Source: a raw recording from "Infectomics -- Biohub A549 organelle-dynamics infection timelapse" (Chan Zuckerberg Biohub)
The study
Live A549 human lung adenocarcinoma cells carrying a fluorescent organelle reporter were filmed on Mantis, a combined label-free and light-sheet microscope, either uninfected or infected with dengue or Zika virus (MOI 5). The collection follows organelles and cell state over time; with this marker there are 12 uninfected, 12 dengue and 6 Zika fields.

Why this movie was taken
It is one uninfected control field (well B4; no virus or vehicle added), a baseline for the infected wells. Top panel: fluorescence, green = SEC61B (endoplasmic reticulum), magenta = mCherry viral infection sensor. From general knowledge, not the record, such sensors are anchored in the endoplasmic reticulum and move into the nucleus when cut by the viral protease. Bottom panel: label-free phase of the same field, one plane. 50 frames, 30 min apart, from 4 h to 28.5 h after the plate's other wells were infected (taking the archive's time as that of the first frame); 0.170 µm per pixel. Fluorescence is a projection that may not span the whole cell depth, reduced in size and shown with gamma 0.7 and fixed contrast; the brightest parts can saturate. Bleaching, drift and focus are uncorrected. Fields of one well can overlap. The field was not chosen for what it shows and may be uneventful.

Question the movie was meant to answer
Without virus, how do the cells, their endoplasmic reticulum marker and the sensor signal look and behave over about a day?

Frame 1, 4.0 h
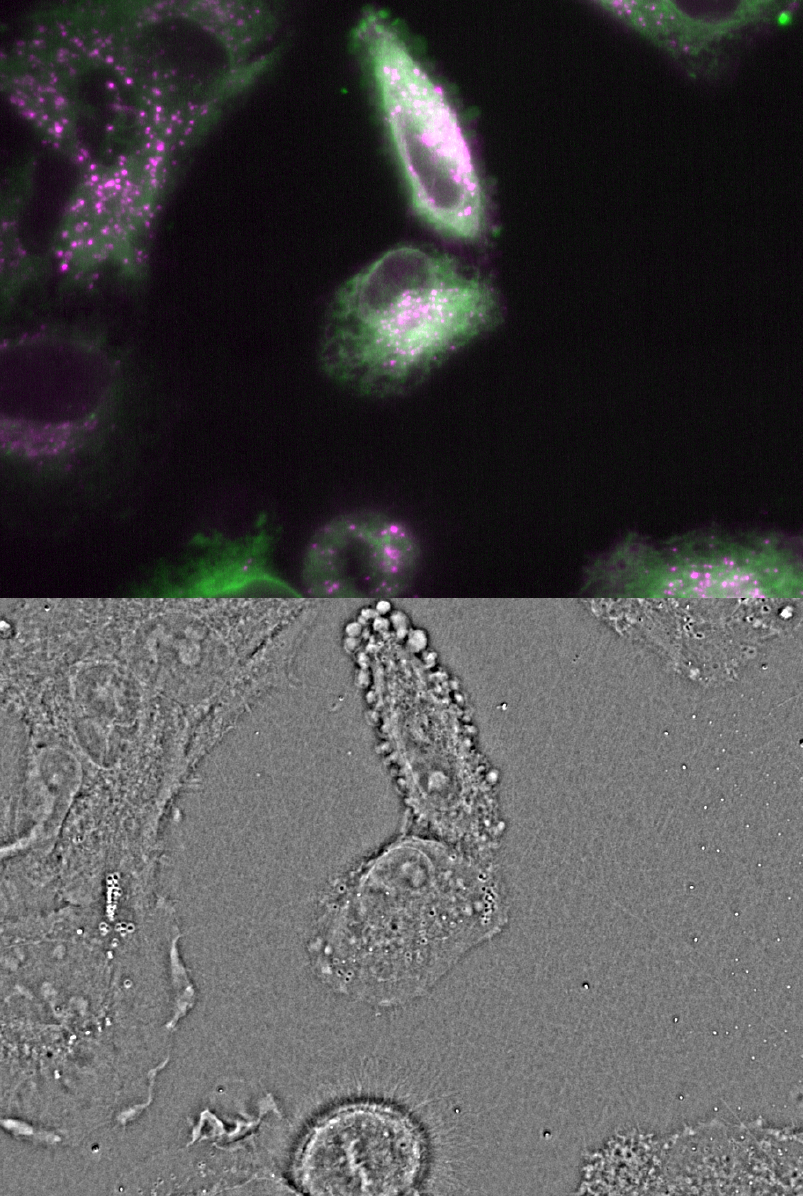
These A549 lung carcinoma cells carry two reporters. SEC61B is a subunit of the channel through which new proteins enter the endoplasmic reticulum (ER), so it outlines the ER and nuclear envelope. The mCherry sensor, in designs of this kind, stays tethered to ER membrane until a viral protease cuts it and its fragment enters the nucleus. Dengue and Zika replicate on ER membranes; with no virus here, the movie tests how much ER, sensor and cell shape vary on their own.

The sensor looks uncut: nuclei in the interphase cells are dimmer in mCherry than the cytoplasm around them, though the central cell's nucleus is not empty. Much of the sensor sits in cytoplasmic puncta, clustered beside the nucleus in the central cell. Uninfected cells that lack the sensor show almost no signal in this channel, so the puncta are not autofluorescence. They are probably lysosomes, where mCherry released from a fusion stays fluorescent [PMC3931630], though aggregates are possible. SEC61B forms a dense perinuclear ER that loosens into a network at the thin edges, and its level differs widely between neighbours.

The cells are sparse and in different states. Spread cells hold a flat sheet on one side, while the elongated bright cell is studded with surface blebs, a sign of cortical contraction or stress that is not yet evidence of death. At the lower edge a cell has rounded up in mitosis, held by radiating retraction fibres, with a central bar that fits a metaphase plate and an ER pushed to its periphery.

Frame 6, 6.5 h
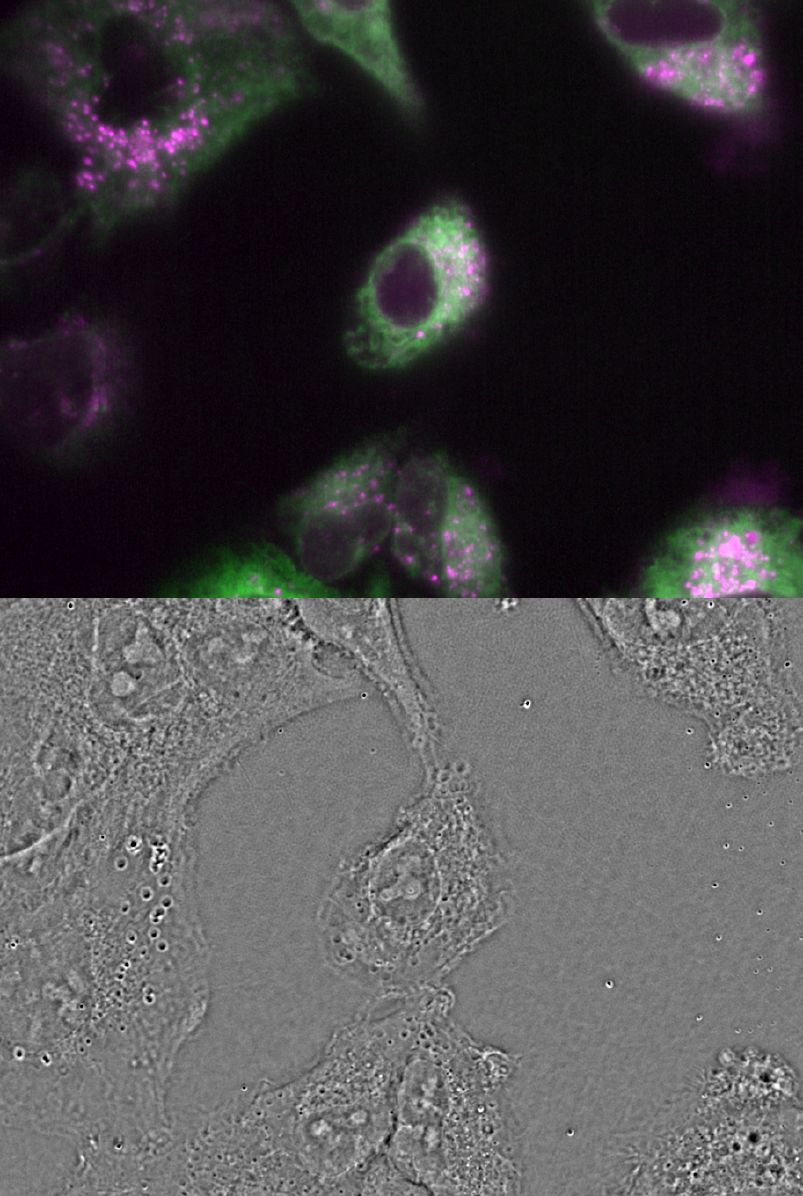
The mitotic cell completed its division, and the blebbing cell recovered, so both are normal behaviour for uninfected cells. Between 4.0 and 4.5 h the metaphase cell split into two daughters. By 5.0 h SEC61B outlined their nuclei, and they then flattened, showed distinct nucleoli and extended toward the central cell. Both inherited mCherry puncta, some lying beside the new boundary at 4.5 h.

The elongated cell still blebbed at 4.5 h but was almost smooth by 5.0 h. It then moved up beside the sheet, trailing a thin process, so its blebbing was not death; its cortex probably regained firm attachment to the membrane as it respread.

In the upper-left cell, scattered puncta gathered into a crescent beside the nucleus. Dynein-driven transport of lysosomes would do this, though aggregates can travel the same way. A faint mCherry tint lies over some interphase nuclei. In the central cell it was present from the start and from 5.0 h holds at about half the cytoplasmic level, so it is not building up. The nucleus there has two to four times more mCherry relative to SEC61B than the cytoplasm does, which blurred ER alone would not give; a little free mCherry is more likely. It sets a baseline for judging cleavage.

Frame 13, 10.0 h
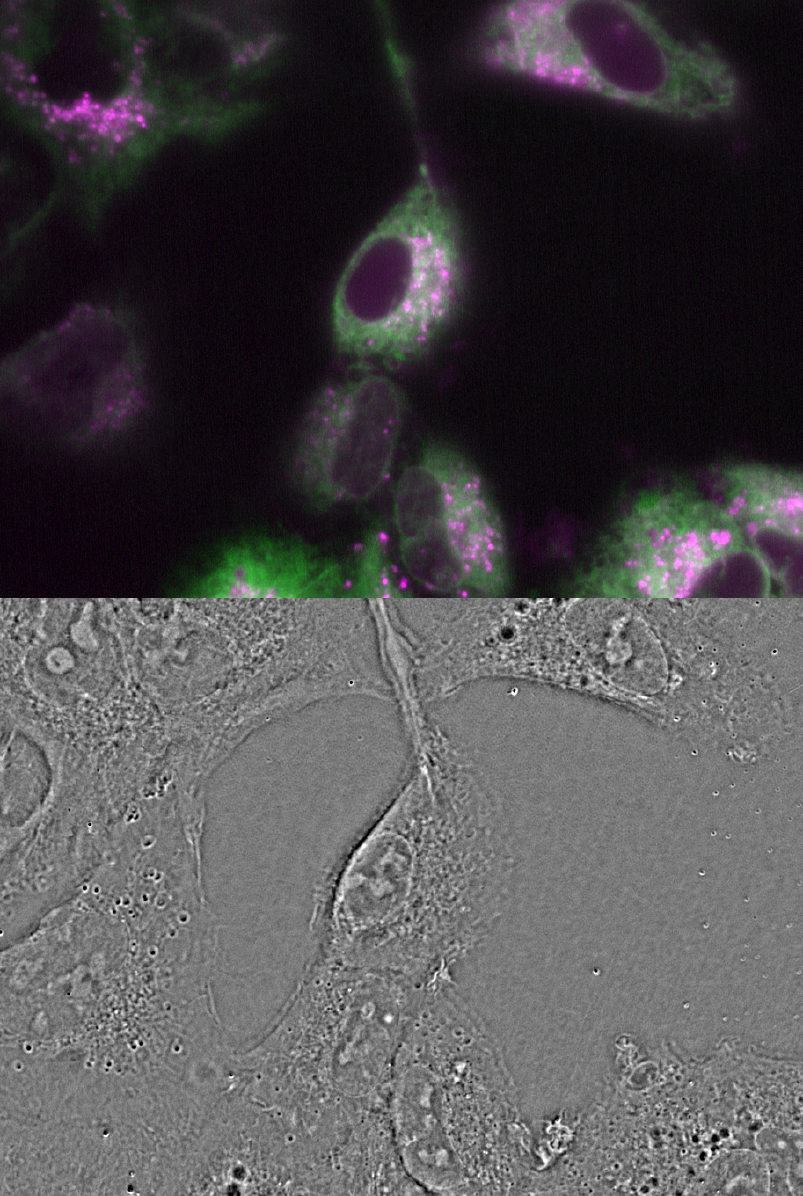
The uninfected cells are migrating, reshaping and linking up. The two daughters slide past each other while keeping contact, their nuclei moving from side by side to one above the other, and the upper one presses against the central cell. That cell, broad at 6.5 h, draws its left side into a taut concave edge from about 8.0 h while spreading a thin lamella on the other. Its tip meets the slender, SEC61B-containing process from above; tension through these contacts, probably actomyosin-based, would explain the teardrop shape.

The upper-right cell turns round: its puncta-rich cytoplasm moves to the opposite side of the nucleus and its leading ruffles give way to a smooth arched edge, so organelle position follows polarity. Both it and the lower-right cell, where ruffling is also vigorous, gain round vesicles from about 7.5-9.0 h. Phase shows them darker than cytoplasm, whereas dense nucleoli are bright, and the larger ones coincide with gaps in the ER. Fluid-filled macropinosomes taken up by the ruffles are therefore more likely than lipid droplets.

Puncta remain cytoplasmic. The nuclear mCherry tint stands out more in the central cell only because SEC61B light over the nucleus falls; mCherry itself stays near half the cytoplasmic level, so this does not indicate cleavage. The brief dimming at 7.0 h was defocus.

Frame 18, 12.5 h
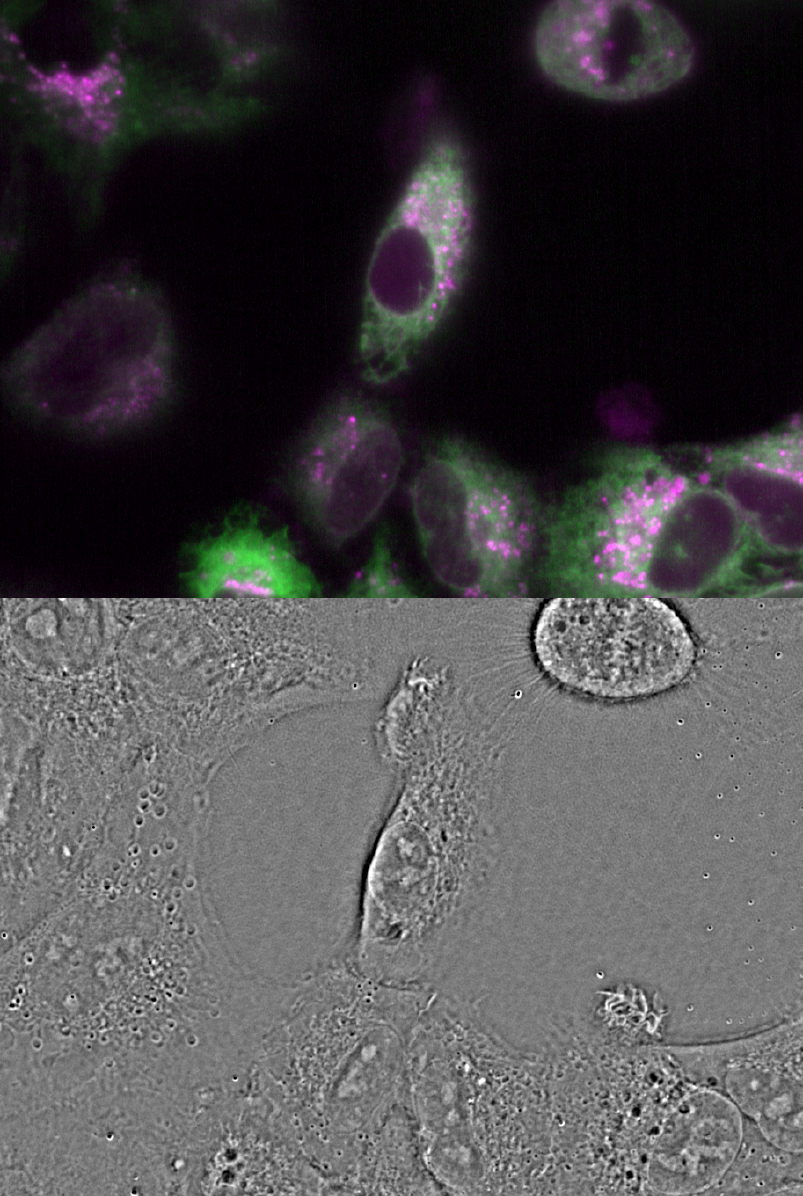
The upper-right cell enters mitosis, the second uninfected cell here to do so. It is still spread with an intact nucleus at 11.5 h; by 12.0 h its nuclear outline and nucleoli have gone, and by 12.5 h it is round and held by retraction fibres. A central bar excluding both reporters fits a metaphase plate seen edge-on, with ER around it and puncta to either side. Nuclear envelope breakdown thus mixes nuclear and cytoplasmic contents without any protease.

The process from above keeps only a trace of SEC61B by 11.0-11.5 h, loses it by 12.0 h, and is gone by 12.5 h. The central cell, apparently freed, elongates and ruffles into the vacated space.

Its ruffle and the one at the lower right, which sits at the tip of the right-hand neighbour's process, carry a diffuse mCherry haze but almost no SEC61B or puncta; the lower-right haze fades when that edge flattens at 12.0 h and returns with the ruffle at 12.5 h. Sensor-free cells give no such haze, so it is mCherry. Some is therefore probably not ER-bound: soluble or at the plasma membrane. A soluble pool would favour free mCherry over out-of-focus light as the source of the nuclear tint.

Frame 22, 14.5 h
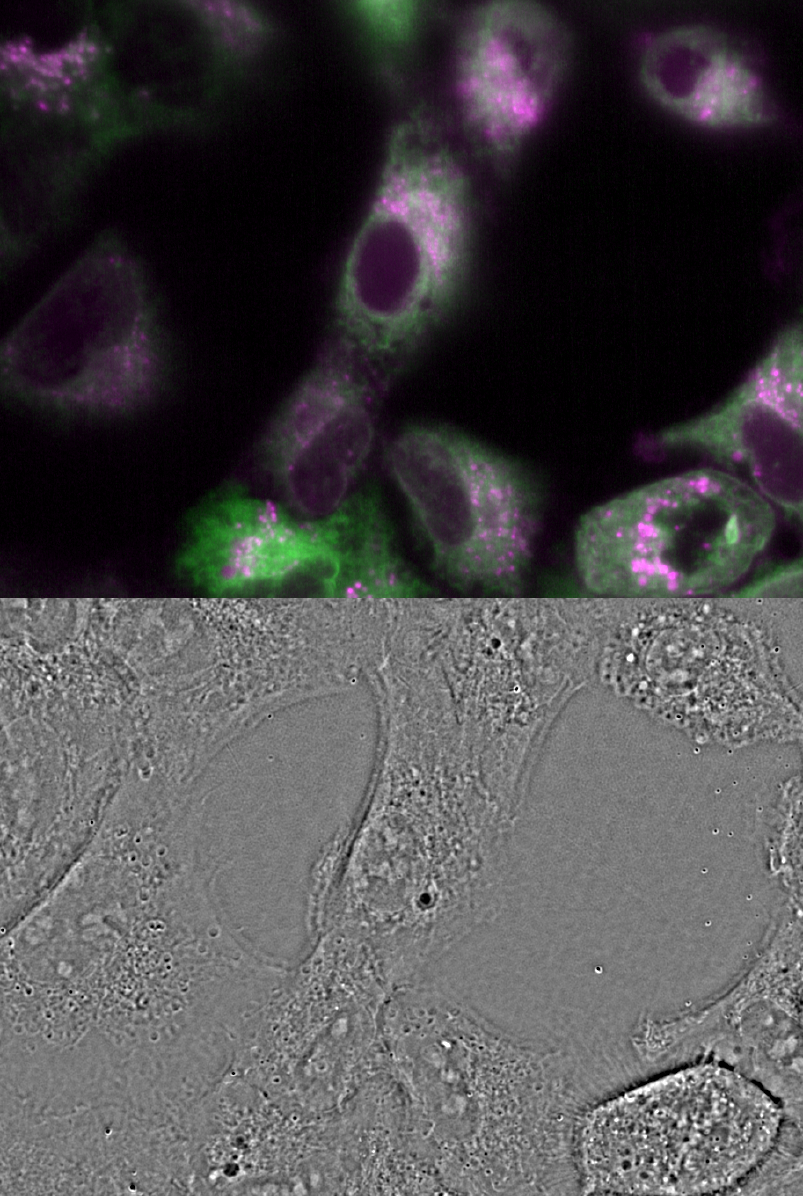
The upper-right cell has completed mitosis and a third uninfected cell, at lower right, enters it, so the culture is still proliferating. By 13.0 h two daughters stand where the metaphase cell was, and by 14.5 h each has a nucleus darker in mCherry than its cytoplasm: after mitotic mixing, the sensor is again mainly cytoplasmic. The left daughter has flattened against the central cell; the right remains more compact and granular.

The lower-right cell keeps its nuclear outline at 14.0 h but by 14.5 h has rounded on retraction fibres. Its ER and puncta surround a dark region, probably condensed chromosomes. A bright SEC61B lens within it may be membrane from the faint intranuclear strands seen earlier, perhaps nuclear-envelope invaginations.

With this cell drawn back, the right-hand neighbour's process stands alone, and its tip still carries an mCherry haze ahead of SEC61B. The central cell now bridges cells above and below, its edges concave, which suggests renewed tension.

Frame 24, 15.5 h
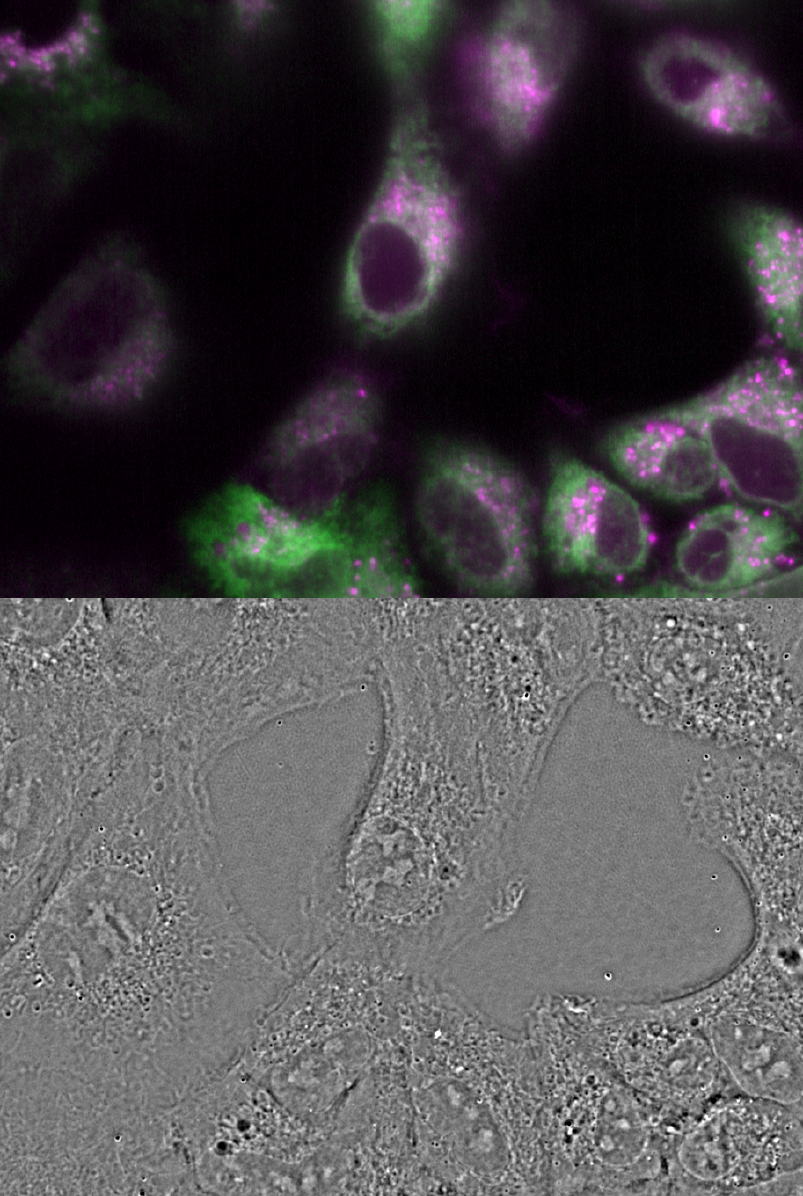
The lower-right cell has divided into three, most likely a tripolar mitosis. Within 30 minutes the single rounded cell is replaced by three small cells in its footprint, each with puncta and a nucleus. Extra centrosomes, common in cancer lines, can build a three-pole spindle, though neither poles nor chromosomes are labelled here. Such divisions usually share chromosomes unequally, so the daughters may be aneuploid; no virus is needed to cause this.

At 15.0 h the daughter nuclei are lobed or split into dark compartments by SEC61B-positive membrane, as if the envelope were re-forming around separate chromosome groups. By 15.5 h two are single, rounded nuclei, while the right one keeps an internal membrane fold and its cell stays rounder. The nuclei carry faint mCherry, still below the cytoplasm.

The central cell's lower lamella ruffles, and mCherry without SEC61B again marks the ruffle, supporting a pool not bound to ER. Another cell advances from the right.

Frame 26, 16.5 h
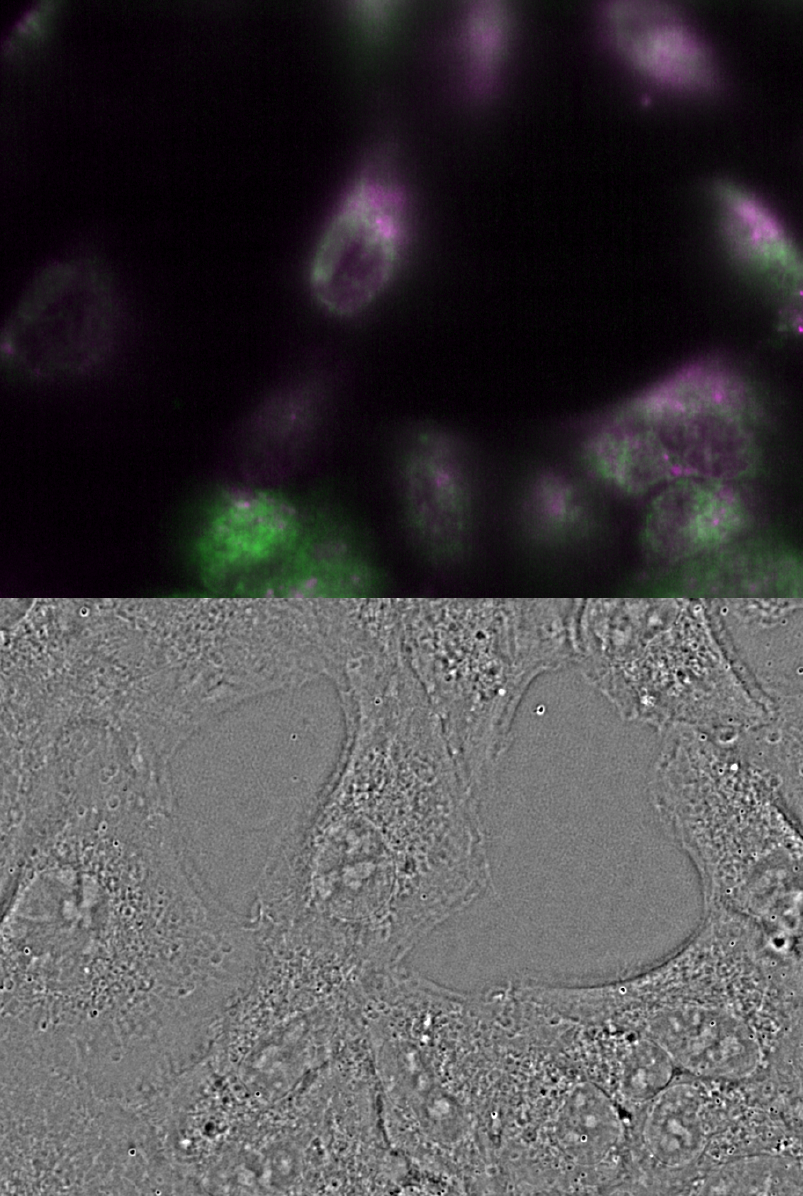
The three daughters of the probable tripolar mitosis survive the hour and a half after they appear and settle into interphase-like form. By 16.0 h the right daughter's nucleus has lost the SEC61B-positive fold that divided it, and by 16.5 h phase shows nuclei with nucleoli in closely packed cells. The envelope has probably smoothed as the nucleus expanded, though a fold can also leave the imaged plane. Survival so far says nothing about whether their chromosomes were shared equally.

The central cell's ruffling margin unfurls at 16.0 h, then settles into a smoother, pointed lamella by 16.5 h. Its neighbours' edges around the open space also become continuous arcs, consistent with contractile tension between adhesions.

At 16.5 h SEC61B and mCherry dim and blur in every cell while phase stays sharp, so the fluorescence plane has shifted rather than the reporters being lost. Weaker nucleus-to-cytoplasm contrast here cannot be read as sensor cleavage.

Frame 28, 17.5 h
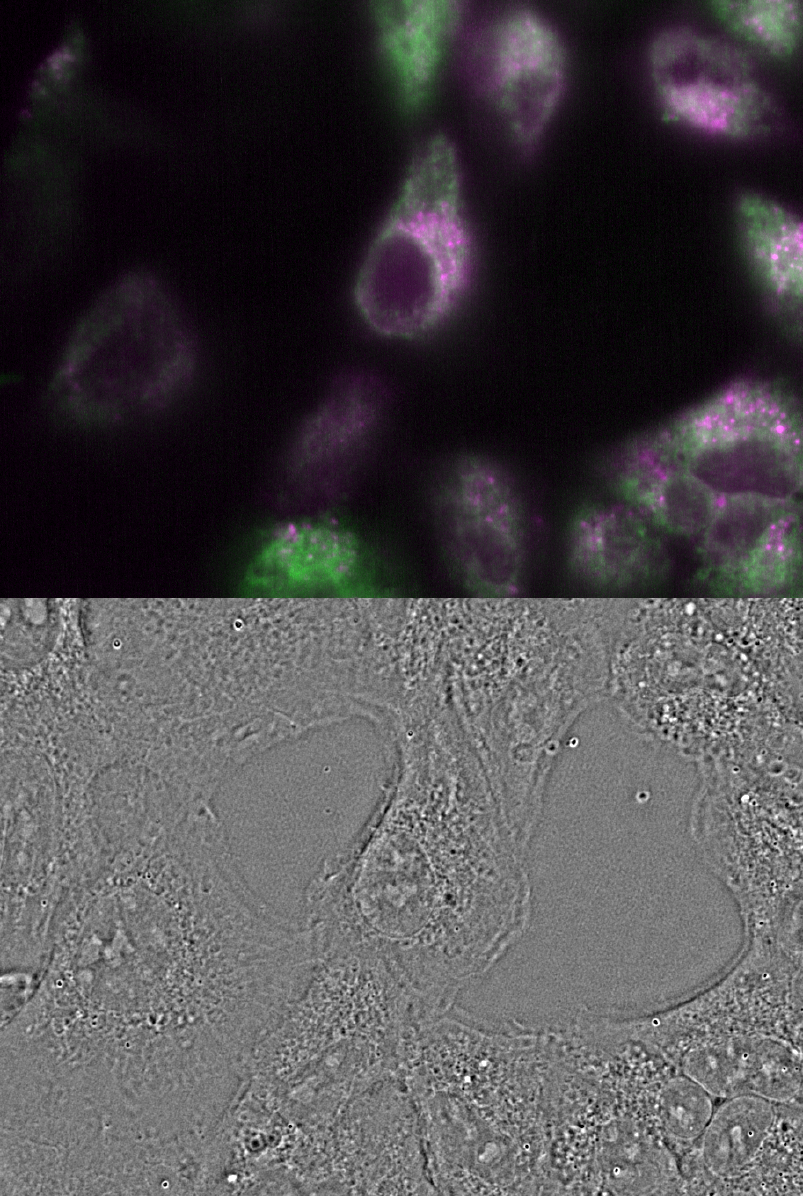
The cells changed little while focus is only partly restored: SEC61B and the mCherry puncta return in every cell, which confirms that the 16.5-17.0 h dimming was optical, but many flat cells are still blurred. The open spaces keep nearly the same outlines while the whole field shifts together by about 10 µm at 17.0 h, so this displacement is drift rather than migration.

The blur is itself a useful control. In the central cell the nucleus stays tinted with mCherry and low in SEC61B, but its mCherry reads about 0.64 of the cytoplasm against about half in sharp frames. Defocus alone therefore raises the apparent nuclear share, and this is baseline, not evidence of cleavage. The tint persists where SEC61B is low, which still favours a small soluble mCherry pool, although light from nearby mCherry-rich puncta could contribute.

In the cluster around the tripolar division, the small round nucleus belongs to the upper daughter. It lies between the right daughter's flattened nucleus and the large nucleus of the older right-hand neighbour, which is not a sister. Unequal chromosome shares could explain the small nucleus, but so could differences in spreading or packing.

